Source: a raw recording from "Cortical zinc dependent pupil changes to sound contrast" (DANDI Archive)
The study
The authors play awake, head-fixed mice background sounds of equal mean level but low or high contrast (narrow or wide spread of sound levels), while imaging auditory cortex and filming the pupil. They ask whether contrast changes pupil diameter and whether this depends on synaptic zinc, using the zinc chelator ZX1, ACSF vehicle, and mice lacking the vesicular zinc transporter ZnT3.

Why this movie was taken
It is one trial of many, not chosen for what it shows. It is a baseline trial, before any chelator, in a female ZnT3 wild-type mouse (AA0334, 46 days old). Two-photon imaging of right auditory cortex, 5 frames/s, 0 to 33.8 s. Viral GCaMP6f (CaMKII promoter, mainly excitatory neurons) brightens as calcium rises with firing. Left: fluorescence. Right: dF/F against each pixel's 25th percentile over the clip, not a pre-sound baseline (-6.4% black, +283.9% white). No sound 0-4 s; high-contrast chords (40-70 dB) 4-14 s; low-contrast chords (50-60 dB) 14-24 s; no sound afterwards. Authors' motion-corrected copy, smoothed over three frames. Field-wide mottling can be depth shift rather than firing. Scale not recorded; no pupil values given for this trial.

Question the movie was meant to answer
Does fluorescence in auditory cortex change with sound onset, contrast switch or sound offset, and if so, where and when?

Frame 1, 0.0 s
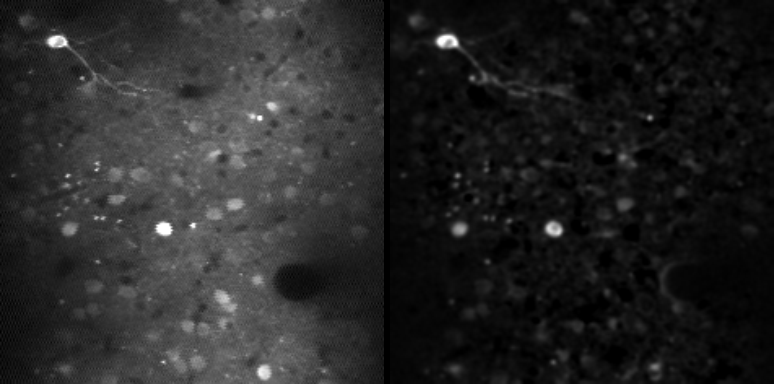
This is auditory cortex in an awake mouse, where excitatory neurons expressing GCaMP6f sit in a felt of dendrites and axons, the neuropil, which supplies the diffuse glow between the cell bodies. The large dark oval is probably a blood vessel, and smaller dark gaps are vessels or unlabelled cells. When a neuron fires, calcium enters through voltage-gated channels and GCaMP6f brightens within a fraction of a second, then dims over roughly a second. From other work, auditory cortical neurons adjust their gain to sound contrast, and zinc co-released with glutamate from ZnT3-loaded vesicles modulates synaptic transmission and this gain. Zinc is intact here, so the trial tests the normal response to sound onset, contrast switch and offset.

The cortex is in silence but not at rest. A few neurons already stand well above their own low level for the clip, while most cells and the neuropil stay near theirs. The strongest, near the upper edge, carries the elevation into a branching process, probably a dendrite calcium has entered with back-propagating spikes. Its soma and another below show a bright rim around a dimmer centre, as expected when GCaMP is kept out of the nucleus. This activity precedes any chord, so it is spontaneous or left over from earlier events.

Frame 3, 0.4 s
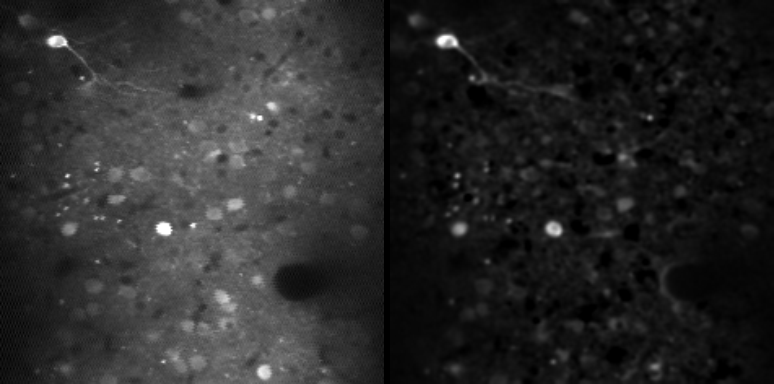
The cortex stays in its quiet, pre-sound state, with the same few neurons elevated and no others joining them. The two strongest somata, the upper one with the branching process and the ring-shaped one below it, hold their signal with little loss over 0.4 s. That is shorter than a typical GCaMP6f decay from a large calcium load, and the smoothing makes neighbouring frames share data, so this steadiness cannot separate continued firing from a transient that is only beginning to fade.

The far part of the upper neuron's process looks slightly fainter while its soma stays bright. Thin dendrites generally clear calcium faster than somata because they have more membrane per volume, but a small depth shift could do the same, so I would not call this a dendritic event. The diffuse neuropil signal meanwhile rises slightly, lifting mean fluorescence about 6% while cell outlines stay put. So small a change in the first frames could be weak network activity or the recording settling, but it means the silent baseline for judging the 4 s onset is not flat.

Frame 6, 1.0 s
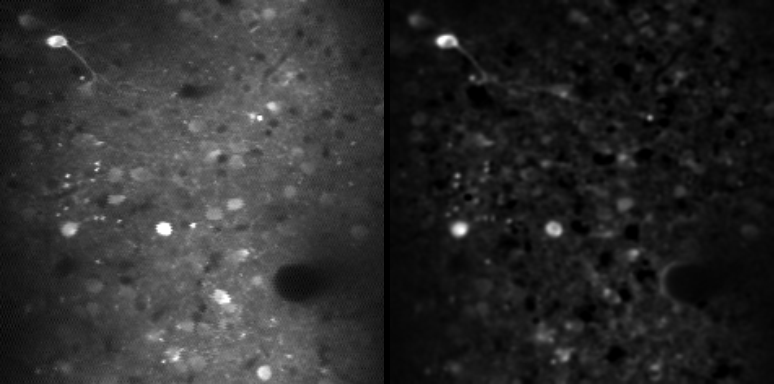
One neuron becomes more active during the silence. The soma to the left of the ring-shaped cell, already moderately elevated, brightens from about 0.6 s through 1.0 s while the ring-shaped cell holds or dims slightly. With its near neighbours steady, a depth shift is unlikely, so calcium is probably entering with a new burst of spikes. No chord has played, so this is ongoing activity that could resemble a sound response if it happened after 4 s.

The lower cortex also brightens as a region: the neuropil there goes from about 15% to 22% above its low level between 0.8 and 1.0 s, and a few cell-sized spots left of and below the vessel rise with it. Shared synaptic input and local firing could do this, but the fluorescence texture changes at the same time, so tissue movement into a slightly different plane may contribute.

The upper neuron's process keeps fading while its soma stays bright, which fits faster calcium clearance in the thin dendrite but does not prove it.

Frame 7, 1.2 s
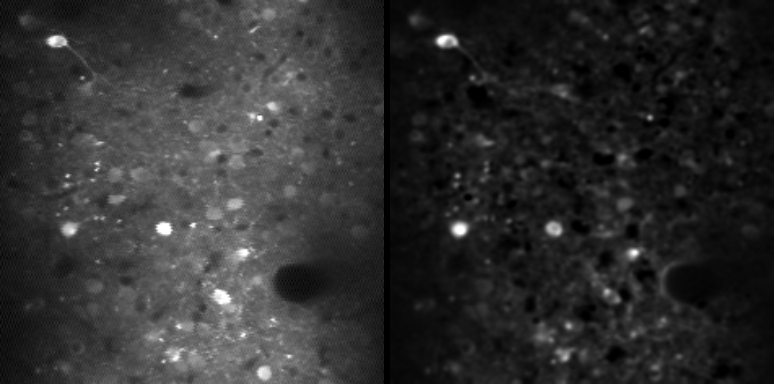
The lower cortex becomes active as a region during the silence. Its neuropil climbs from about 15% to 27% above its low level between 0.8 and 1.2 s, several small spots and the rimmed cell brighten with it, and the upper cortex rises only slightly. Shared local input could drive this, since dendrites and axons supply most of the neuropil signal, but the fluorescence pattern shifts at the same time, so a depth change probably contributes too.

Against that rise, a compact structure up and to the left of the vessel goes from weakly to strongly elevated in 0.2 s. It is smaller than the ring-shaped soma and has a short extension, so it may be the edge of a soma or a thick dendrite. A rise this fast fits calcium entering with a brief spike burst, and smoothing probably blurs its true onset. The soma to the left of the ring-shaped cell also brightens a little more, while the ring-shaped cell holds. The upper neuron's process fades further while its soma stays bright.

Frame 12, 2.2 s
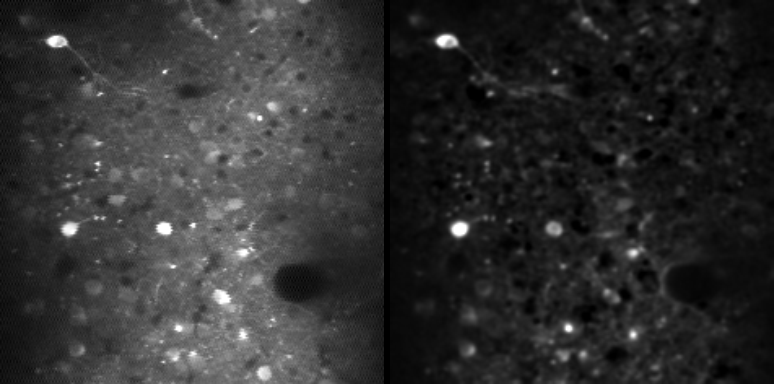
The lower cortex keeps its raised neuropil signal in the silence, near 28-30% above its low level against about 15% in the upper cortex, while single neurons change on top of it. The soma left of the ring-shaped cell brightens further, and a thin beaded process becomes visible between it and a nearby row of spots. Continued spiking could load both with calcium, though the process may also be coming into focus. The ring-shaped cell fades slowly, while the compact site by the vessel peaks around 1.4-1.6 s and then declines, as a brief burst would. Two small spots in the lower cortex rise by about 1.6-1.8 s and stay high, whereas patches around them fade.

The tissue is probably also shifting slightly in depth: a lower-left cell goes from a clear rim to a more filled disc, and fine processes appear near the upper edge. The upper neuron's branches reappear farther out while its soma brightens only a little, so focus may explain their earlier fading as well as faster dendritic calcium clearance does. The pre-sound baseline is therefore both raised and unstable.

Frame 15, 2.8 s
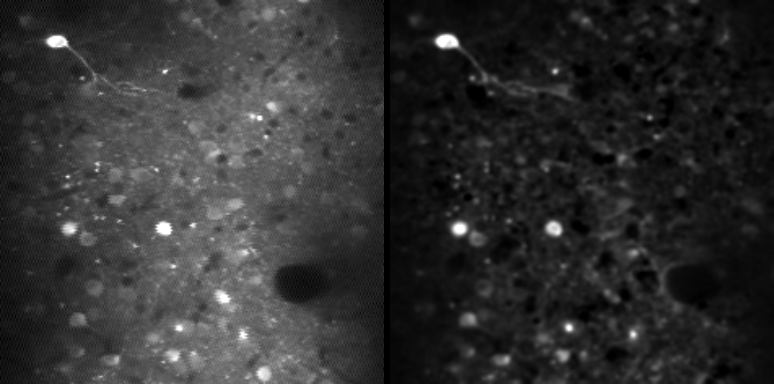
The imaged plane is probably moving through the tissue during the silence, so some cells seem to switch on because they come into view. From 2.6 s a new soma appears touching the bright one left of the ring-shaped cell. That bright soma shrinks slightly and its beaded process fades almost away. The fine processes near the upper edge also fade, while the upper neuron's branches sharpen into continuous lines. Losses and gains together fit a depth shift better than coordinated firing, and weaken my earlier idea that spiking loaded the beaded process.

Two lower-left somata also brighten, one gradually since about 1.8 s and another mostly from 2.6 s. They could be spiking, but the shift could also explain them. The ring-shaped cell reverses its slow fade and brightens from 2.6 s, keeping its rim, so renewed calcium entry is plausible. The compact site near the vessel continues its decline, consistent with an ended burst.

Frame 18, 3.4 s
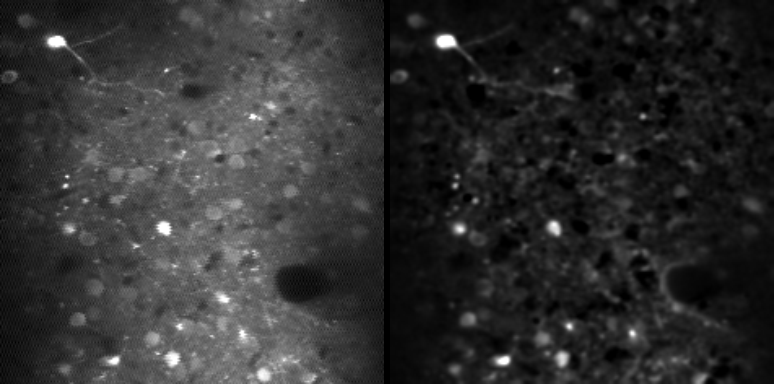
The imaged plane keeps moving to a different level of the cortex, still before any sound. The upper neuron shows this best: its soma stays bright while a second process emerges from it from about 3.2 s, and its first process thins from a branched strand to a single line. Spiking alone would not swap one set of branches for another. Pale somata in the far upper left become clearer, one as a rim around a dim nucleus, and a thin line appears beside the vessel wall.

The ring-shaped cell loses its rim and becomes a lopsided, filled profile, probably a different slice through the soma, which weakens my reading of renewed calcium entry. The soma to its left dims and shrinks, so focus loss may add to any calcium decay.

One lower-left soma brightens sharply by 3.0 s and stays high. A spike burst could do this, but its outline changes too, so the cause is unresolved. This drift will complicate judging the 4 s onset.

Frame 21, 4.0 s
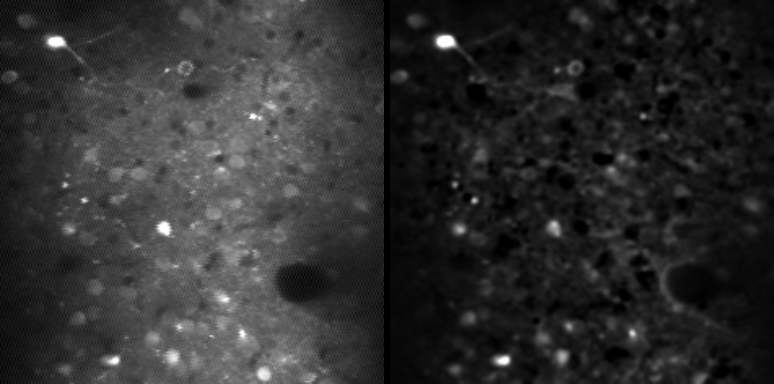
One neuron becomes active right at the silence-to-chord boundary. A soma in the upper cortex, beside the small dark gap and separate from the earlier ring-shaped cell, was indistinct from its surroundings until a trace at 3.8 s. By 4.0 s it is a clear rim around a dark nucleus, while the pale patch and small spot beside it barely change. That selectivity suggests calcium entering with spikes, although a thin process also appears nearby, which could be loading or coming into focus. A smaller spot below the central dark gap brightens too.

These could be the first onset responses, because three-frame smoothing may blend in activity from just after 4 s, but spontaneous firing is equally possible. The neuropil shows no coordinated rise. The earlier ring-shaped cell, the soma to its left and one lower soma fade, as do the upper neuron's branches while its soma stays bright, so calcium decay and continuing depth drift probably overlap.

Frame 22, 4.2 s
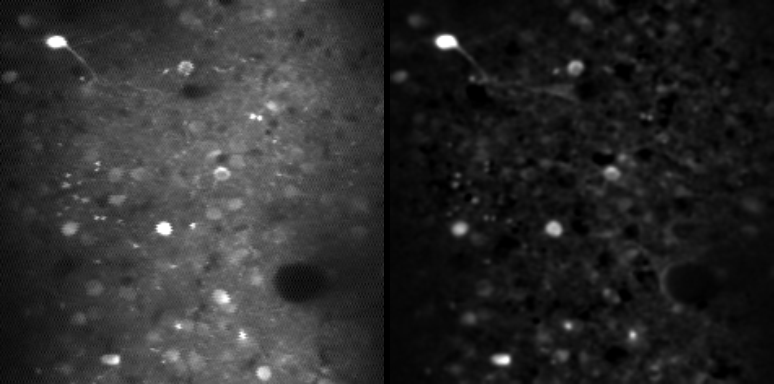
Several excitatory neurons brighten together within 0.2 s of chord onset. The cell that appeared as a rim at 4.0 s becomes a brighter disc, and the small spot below the central dark gap turns out to be part of a soma that now shows a bright upper rim. The earlier ring-shaped cell and the soma to its left, both fading until now, become brighter and rounder. Sound-driven spiking could load these cells with calcium, and their timing makes them the best onset candidates so far.

Tissue movement is clearly involved too, because the fluorescence pattern of the whole field is now changing faster than at any time in the silence. A lopsided profile becoming round, and a rim filling in, are what a new slice through the same soma would give. The upper neuron loses one branch while its other process extends farther, a lower soma fades, and small spots to the left rearrange into pairs. Sound may also have made the mouse move. The neuropil begins to fall, by about 4% in 0.2 s, so any onset activation is confined to a few cells; whether their brightness persists once the plane settles will help decide.

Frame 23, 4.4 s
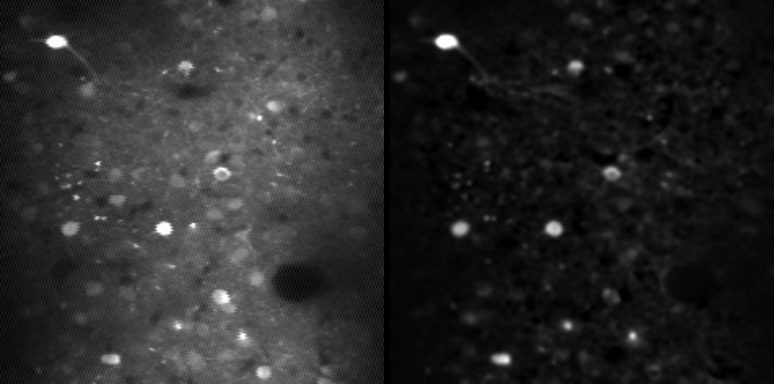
About 0.4 s into the high-contrast chords, diffuse fluorescence drops across the field while the onset candidates mostly hold or gain signal. Mean fluorescence is already about a tenth below its level at 4.0 s, and the upper and lower cortex fall together. Less synaptic and dendritic activity could lower the neuropil, but the imaged plane is jumping at the same moment: the upper neuron's distal process breaks into several thin strands and the vessel's edge fades. In other awake mouse cortex, movement of a few micrometres in depth changes the brightness of small structures by itself (PMC7318612), so the fall cannot be called a response.

The soma below the central dark gap shows a more complete rim around its dimmer nucleus. The earlier ring-shaped cell and the soma to its left stay bright and round, gaining a little. Sustained or repeated spiking would keep calcium high like this, though smoothing makes some persistence automatic. A soma between these cells and the lower bright spots fills out from a faint, broken profile, perhaps a weak new response. The upper candidate beside the small dark gap loses its lower half, so a changed slice through it is likely.

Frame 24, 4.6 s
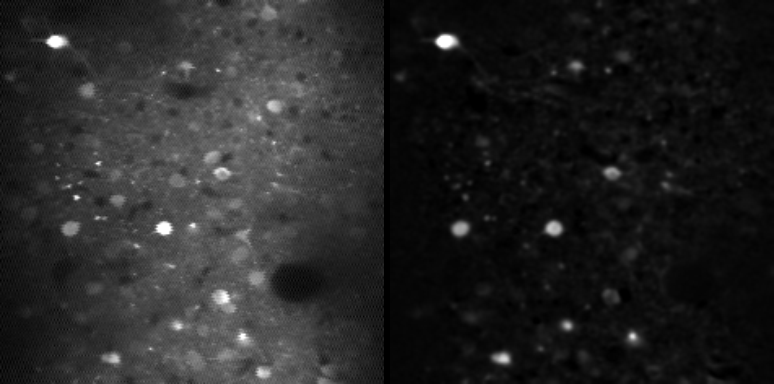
The possible onset responses now separate: two neurons hold most of their calcium signal 0.6 s into the high-contrast chords, while two others lose it. The earlier ring-shaped cell and the soma to its left stay bright and round, as continued firing would allow. Both were already active in silence, however, so persistence alone does not make them sound-driven.

The upper candidate beside the small dark gap shrinks to a faint cap, and the soma below the central dark gap dims and flattens. A brief onset burst followed by calcium decay could do this, but the changed outlines suggest the plane is slicing them differently. Movement has other support: the upper neuron's process nearly vanishes while its soma stays bright, and a pale soma close to that process, which had dropped below its usual level, reappears. The neuropil keeps falling, to about 14% below its level at 4.0 s, so the population signal goes down rather than up after onset, for reasons that the movement leaves open.

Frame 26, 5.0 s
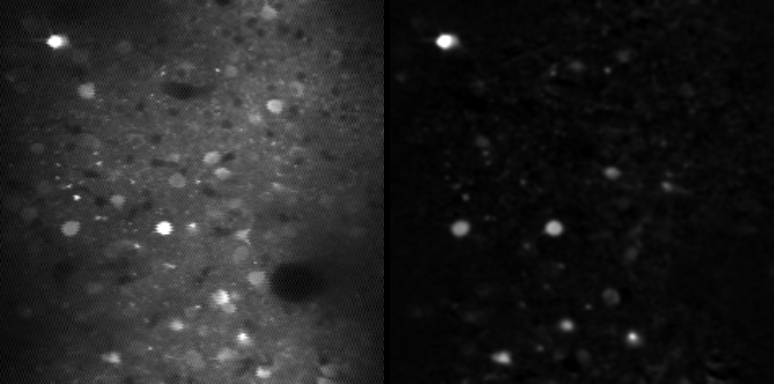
The cortex reaches a lower, steadier state 1 s into high contrast. Mean fluorescence has fallen by about a fifth since 4.0 s, the largest field-wide change so far, and the lower cortex loses the raised neuropil signal it carried through the silence. Reduced input to the neuropil or an end to an aroused, moving state could do this, but the fall coincided with a jump in depth, which could produce it alone. Locking to onset in one trial does not show that the chords caused it.

The brief onset candidates lose their calcium signal while the chords continue. The upper cell beside the small dark gap fades most between 4.4 and 4.8 s and is faint by 5.0 s; the soma below the central dark gap dims more steadily. The field pattern has nearly stopped changing and many pale somata stay put, so falling calcium after a short spike burst now looks more likely. The ring-shaped cell holds and the soma to its left dims only slightly, while the upper neuron's process disappears. A response limited to a few cells would not be unusual: in awake rat auditory cortex, sounds typically drive high firing in under 5% of neurons at any instant (PMC2214813).

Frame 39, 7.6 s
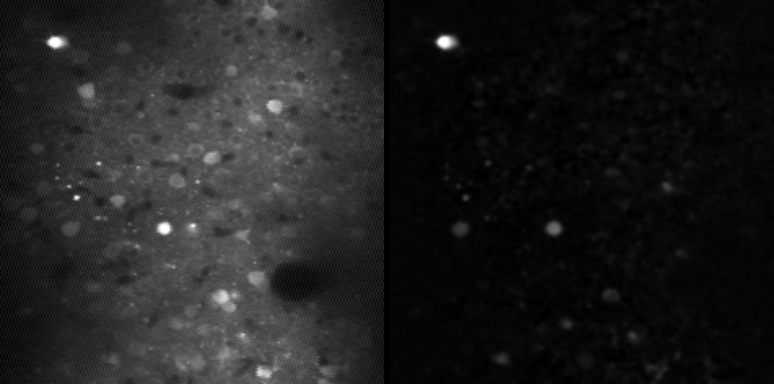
During sustained high-contrast chords, the active excitatory neurons lose calcium signal and no clear new group takes over. The imaged plane has mostly settled since about 5.2 s and most cells keep their outlines, so calcium clearance after reduced firing is likely. The lower bright somata and the soma left of the ring-shaped cell fade steadily with time constants of roughly 2-3 s, the ring-shaped cell more slowly, and the soma below the central dark gap nearly disappears by 7.6 s. These declines outlast a typical brief GCaMP6f transient, so the cells may be firing at a falling rate or clearing a large load.

Because the lower somata were active before sound, their decline need not be adaptation to the chords. The upper neuron stays bright. A faint rimmed soma with a thin process, beside the pale soma at the central dark gap, shows at about 6.8-7.2 s and is weaker again by 7.6 s, perhaps from a few spikes, although slow depth drift continues and a pale soma above the vessel is lost. The neuropil stays near its new low level, so sustained high contrast drives no visible population-wide increase here.

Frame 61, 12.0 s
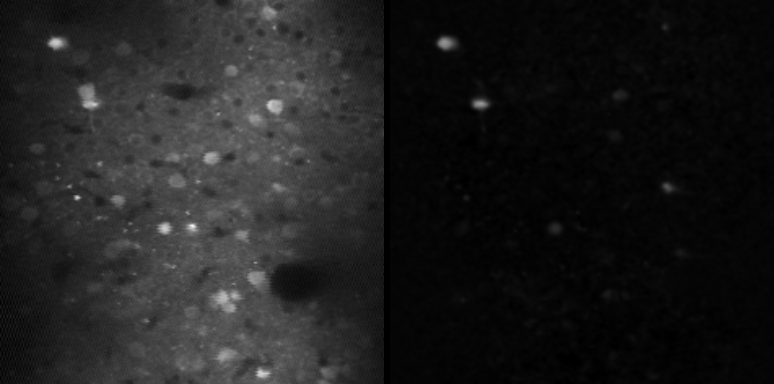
Excitatory neurons keep firing sparsely during the high-contrast chords, with two signals strengthening by 8.4 s, over 4 s after onset and so not onset responses. A flattened profile touching a pale upper-left soma strengthens to 9.0 s and persists, fluctuating, to 12.0 s, with a thin process below it that fades late. Calcium loading a soma and dendrite could do this, but persistence beyond a single GCaMP6f transient requires repeated firing or a plane that has moved onto the cell. The central rimmed soma that showed faintly near 7.0 s flares at 8.0-8.6 s and mostly fades over the next 2 s, as after a brief burst. By 12.0 s its outline cannot be seen, while the pale soma touching it is unchanged, so it is probably dim at rest rather than out of focus.

The ring-shaped cell and its left neighbour keep dimming, and the upper neuron finally declines, mostly after 9.0 s. A compact structure above the vessel instead rises slowly to 11.2 s. The small left-hand spots and lower mottling subside together, probably a depth change. The neuropil still shows no coordinated rise.

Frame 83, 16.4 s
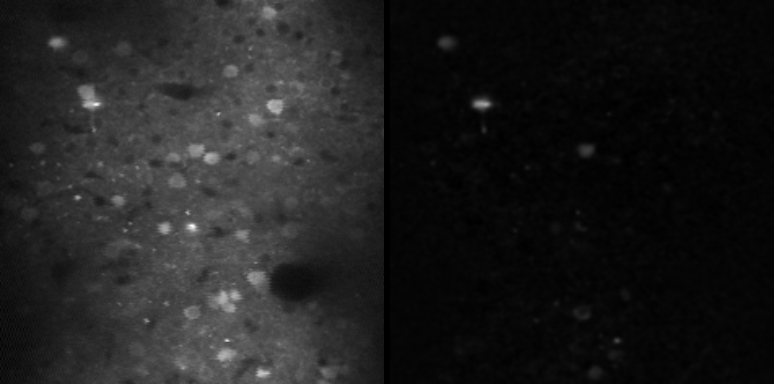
One excitatory neuron fires around the switch to low contrast, but it is the same central soma that flared near 8.4 s, when the sound did not change, so its timing here is weaker evidence for a switch response. Not distinct at 13.4 s, it is barely visible at 14.0 s, a rim around a darker nucleus at 14.2 s, brightest and filled at 14.8-15.0 s, and fading by 16.4 s. Thin processes radiating from it brighten with it, probably dendrites loaded by back-propagating spikes. The pale soma touching it barely changes, so a calcium transient from a spike burst is more likely than drift. Its start falls within about one frame of 14 s, yet its peak near 100% exceeds the earlier 38%, so a switch-driven burst and spontaneous firing both remain possible.

The compact structure above the vessel instead peaks around 12.8-13.4 s with a short extension, then decays across the switch, so its burst began before it. A lower soma left of the vessel shows a faint rim from about 15.0 s that lingers. The upper neuron keeps dimming, while the flattened upper-left profile stays high and its process returns. The neuropil changes by only 2-3% around the switch, no more than its ordinary wandering during the chords.

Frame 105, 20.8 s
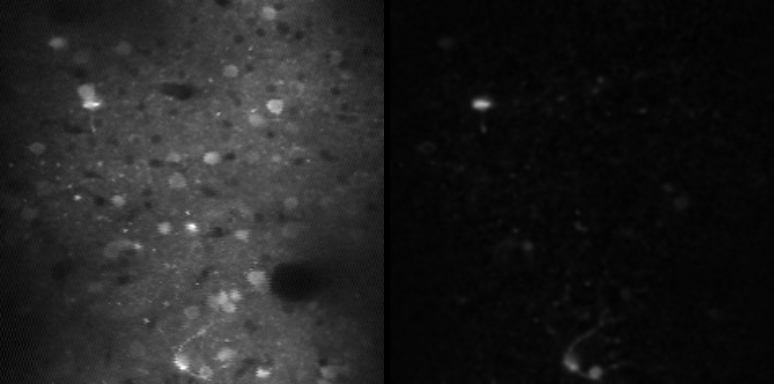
One excitatory neuron near the lower edge becomes strongly active about 6 s into low contrast, too late to be a switch response. It is only a trace at 20.0 s, but by 20.8 s its soma and a long curved process, probably a dendrite, are bright together. Back-propagating spikes could load both with calcium within that time, and most neighbouring somata keep their outlines. A small depth shift may still help reveal it, because scattered fine spots and a few faint somata appear at the same time. The rounded soma beside it was already elevated from 16.4 s, so the two did not switch on together.

The switch candidate fades gradually and is nearly gone by 20.0 s. That tail outlasts a typical single GCaMP6f transient, so declining further firing or a large load is likelier than one brief burst. The upper neuron also dims, while the flattened profile dips by 20.0 s and recovers. The neuropil still shows no sustained, coordinated rise.

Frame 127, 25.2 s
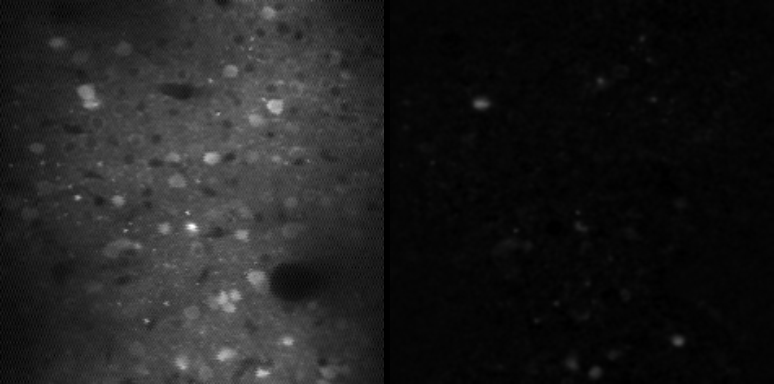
A small set of neurons becomes active around sound offset, but part of it starts before the sound stops. One soma below the large vessel is the clearest offset candidate: it has at most a trace at 23.8 s, is distinct at 24.0 s, peaks near 24.6 s and is clearly dimmer by 25.2 s, as a brief spike burst followed by GCaMP6f decay would give. The central soma that fired at the contrast switch brightens again, weakly, from 23.8 s, so it is now active at a third separate time. A fine process on the upper right appears from about 23.6 s, followed by scattered neurites and spots at 24.2-24.8 s. Nearby somata keep their outlines, which favours shared input over drift, though one event cannot exclude spontaneous firing.

The neuropil rises with this by about 4%, from 23.6 s to a peak at 24.2 s, then falls through 25.2 s; because it began before offset, it is not clearly an offset response. The flattened upper-left neuron stays high through low contrast, then dims from about 24.0 s as its process disappears. Losing sound drive or leaving focus could both explain this. A compact spot in the upper cortex peaks near 24.0 s after a rise that began earlier. The lower-edge neuron's dendrite fades by 22.2 s, before its soma, while the neighbouring round soma keeps brightening to about 23.4 s and then declines.

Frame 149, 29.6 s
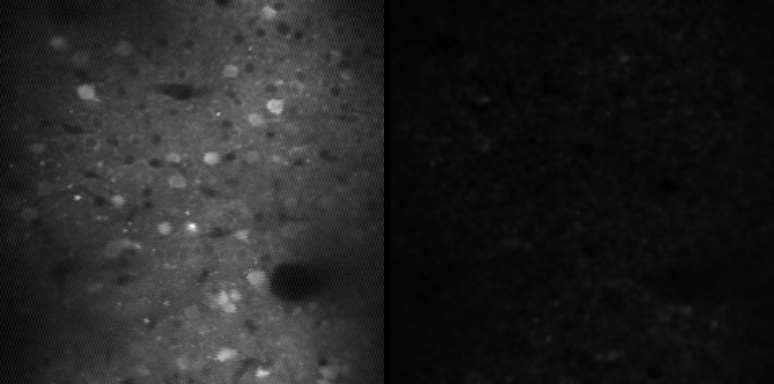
The active excitatory neurons fall silent after the sound, but the neuropil does not stay quiet. The flattened upper-left neuron drops most by 26.0 s and is almost gone by 28.8 s, while the pale soma touching it stays bright, so calcium clearance after reduced firing is likelier than a large focus change. The offset candidate below the vessel declines steadily but is still faintly visible at 27.4 s; that tail makes my earlier reading of one brief burst less secure, since a few further spikes or a large calcium load may have prolonged it. A thin process left of centre appears at 28.2 s and is gone by 28.8 s, either a brief dendritic signal or a neurite crossing focus.

The diffuse signal meanwhile swells and ebbs as a whole: it dips near 25.8 s, rises about 7% to 27.2-27.4 s, and falls back to its quietest at 28.6-28.8 s. From 29.2 s it climbs again, already about 11% above that low at 29.6 s. The field pattern stays stable throughout, so neuropil activity shared across the region fits better than a depth shift, although calcium was not separated from changes in blood absorption. Such waves in silence, more than 3 s after offset, suggest slow shifts in network or arousal state rather than an offset response.

